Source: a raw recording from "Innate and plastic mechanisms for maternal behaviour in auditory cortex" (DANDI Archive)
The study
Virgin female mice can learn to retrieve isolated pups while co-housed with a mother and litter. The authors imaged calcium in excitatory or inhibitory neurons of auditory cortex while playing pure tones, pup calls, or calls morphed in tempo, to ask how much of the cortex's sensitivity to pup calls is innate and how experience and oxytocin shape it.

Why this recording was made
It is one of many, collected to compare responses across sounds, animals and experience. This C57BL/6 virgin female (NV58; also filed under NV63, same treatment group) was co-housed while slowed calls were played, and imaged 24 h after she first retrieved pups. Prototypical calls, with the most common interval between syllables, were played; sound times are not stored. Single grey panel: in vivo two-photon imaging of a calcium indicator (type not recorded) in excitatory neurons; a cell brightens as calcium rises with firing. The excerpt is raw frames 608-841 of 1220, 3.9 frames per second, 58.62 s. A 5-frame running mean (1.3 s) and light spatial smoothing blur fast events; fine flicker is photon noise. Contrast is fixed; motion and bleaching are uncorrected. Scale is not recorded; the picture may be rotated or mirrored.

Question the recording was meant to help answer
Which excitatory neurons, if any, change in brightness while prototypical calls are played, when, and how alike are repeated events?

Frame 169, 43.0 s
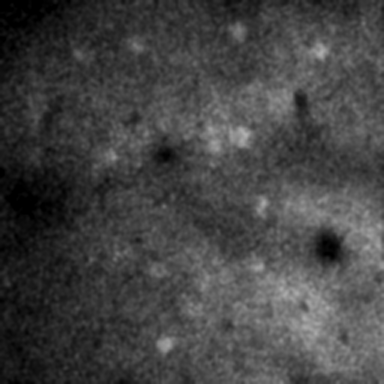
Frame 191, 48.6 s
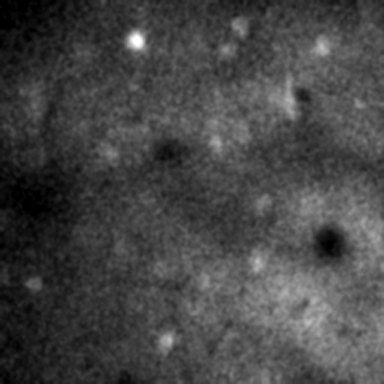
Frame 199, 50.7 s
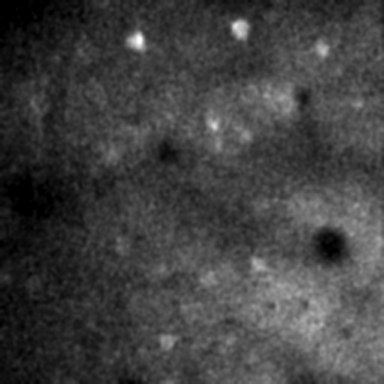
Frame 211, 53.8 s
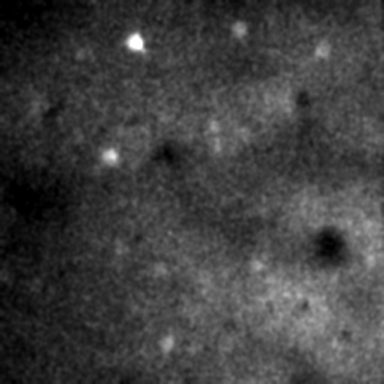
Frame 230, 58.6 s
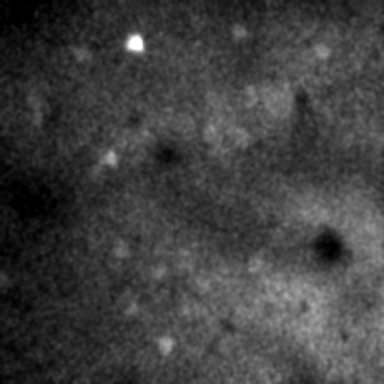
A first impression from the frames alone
A neuron with only brief, weak events switches to a near-clipped calcium plateau lasting over 12 s. Seen: the cell gives short rises near 5, 25, 32 and 37 s that clear within seconds. From about 45.8 s it stays near or above the display range to the end, with only small dips near 47 and 51 s, while its neighbours rise and fall. Known: a brief burst normally clears in about a second to a few seconds. Inference: persistent or repeatedly renewed firing, a long plateau, or failing calcium extrusion. The cell's own earlier fast decays argue against permanently slow clearance. The tissue slip at 48 s comes after the onset, so it cannot have started the plateau.

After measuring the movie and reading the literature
Neuron's bright "plateau" rises and falls repeatedly
A mouse auditory cortex neuron that had shown only small flashes became much brighter for the last 14 seconds of the clip, but the glow was not steady: it surged four times with three deep dips that the display limit partly hid, so firing was probably renewed, either as separate bursts or as continuous firing of changing rate.

The first reader saw a neuron with small, brief calcium events turn into a near-clipped plateau for over 12 s. The step up is real. The steadiness is not.

After reversing the display scale and registering frames, the cell's early events peak at 668 units or less. It then climbs from 308 to 1136 units by 45.8 s and is still high when the clip ends. Tissue slip begins at about 48 s, so it did not cause the onset.

Clipping and averaging made the flat look. In the later peaks up to 57% of the cell's disc is at the display limit. In an annulus with at most 1% of pixels clipped, 3 of 3 troughs fall 45, 53 and 43% below the preceding peak. A flat plateau with the cell's earlier fluctuations never gave such drops in 2000 simulations. Two cautions apply. A dim outer ring of never-clipped pixels shows the second and third troughs but not the first, and an automatic rule on the disc counts three late peaks, not four. The second trough also overlaps the slip, although vessel contrast hardly changes.

What is shown, then, is one cell whose signal surged repeatedly without reaching baseline. I infer renewed firing (about 0.9). I cannot say whether it came as separate bursts. The cell's own earlier decays take 1.3-2.05 s; with that decay, a single continuous block scores better than four bursts after a penalty for parameters. With a decay of 3-5 s, four bursts score better. A constant-rate block still leaves about a third of the variance unexplained, so firing would have to wax and wane.

A thin process lights with the soma at onset and the centre is darker than the rim, which argues against gross indicator overload then; later clipping hides the centre. Complete failure of calcium clearance does not fit drops of about half.

Long events are uncommon. Two of 23 active cells in this movie stayed above half maximum for 10 s or more, and 0 of 126 in five other movies. The other long event here has one peak, so the multi-peak form was seen once. No other clip shows this field. Onsets share no period in this movie and call times are not stored, so a link to pup calls is untested.

The source paper could not be opened. The nearest paper opened describes sparse bursting cells in auditory cortex that emerge over days of learning. What remains is one bout of vigorous, uneven activity, made to look like a plateau by processing. Raw frames through 1220 with call times would settle its shape, end and trigger.

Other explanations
1. Separate bursts summing (about 0.5): FOR four peaks 3.6-4.3 s apart, deep troughs, better fit with decay of 3-5 s. AGAINST worse penalised fit with the cell's own decay, no return to baseline.
2. Continuous firing of changing rate (about 0.4): FOR inferred drive stays positive in the troughs with decay of 1.5 s, better penalised fit of a block at the measured decay. AGAINST a constant-rate block leaves a third of the variance unexplained, so the rate must vary.
3. Flat regenerative plateau or failed extrusion (about 0.05): FOR high to the end, no trough reaches baseline, first trough absent in the never-clipped outer ring. AGAINST 3 of 3 troughs in the less-clipped annulus, 0 of 2000 simulations. Slower clearance adding to renewed activity is not excluded.
4. Indicator overload or nucleus-filled cell (about 0.02): AGAINST darker centre at first peak. Cannot be judged at peaks 3-4, where the centre is fully clipped.
5. Slip or focus as cause of the brightening (about 0.02): AGAINST onset and first trough before it. It may shape 48-52 s.
6. Locking to regular calls: no common period among 34 onsets in this movie (3.4; chance limit 6.3). Two of the five other movies exceeded chance, so the test can find one. Irregular calls, or locking in this cell alone, untested.

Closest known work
Nearest opened: PMC10703882 (passages): sparse bursting cells emerge in mouse auditory cortex over days of learning, and cells also burst spontaneously at about 0.025-0.04 Hz. Same: sparse bursting, also without sound. Differs: change over days and isolated bursts; here four surges within 14 s in one cell, spikes not recorded. What is left as new is only this description of one bout.
PMC7459331 (passages): high-rate bursts of 100-200 ms to a trained sound. Differs: brief, locked to known sounds.
PMC8060029 (passages): paired spikes and fluorescence, about linear peak for 1-5 spikes. Same: basis for summation. Differs: short events.
PMC9699699 (passages): long GCaMP expression gives nuclear filling and wider events in cultured neurons. Differs: no filling seen at first peak.
PMC8387235 (passages): related co-housing study; no single-cell plateau in the passages read.
PMC5604087 (abstract only): interictal-like events in GCaMP6 mice; very large events (>1.0 mV local field potential, >10% widefield signal), ours is one cell. PMC2214813 (abstract only): non-transient response types in unanaesthetised auditory cortex.

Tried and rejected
Brightening as clipping alone: rejected, the annulus with 1% or less clipped pixels rises too. Flat plateau with the cell's own fluctuations: 0 of 2000. Slip as cause of onset: rejected by timing. Shared period in this movie: not found. Same cell in other NV58 clips: different field. My earlier claim that bursts clearly beat a continuous block: withdrawn, the penalised comparison depends on assumed decay. Source paper: not readable.

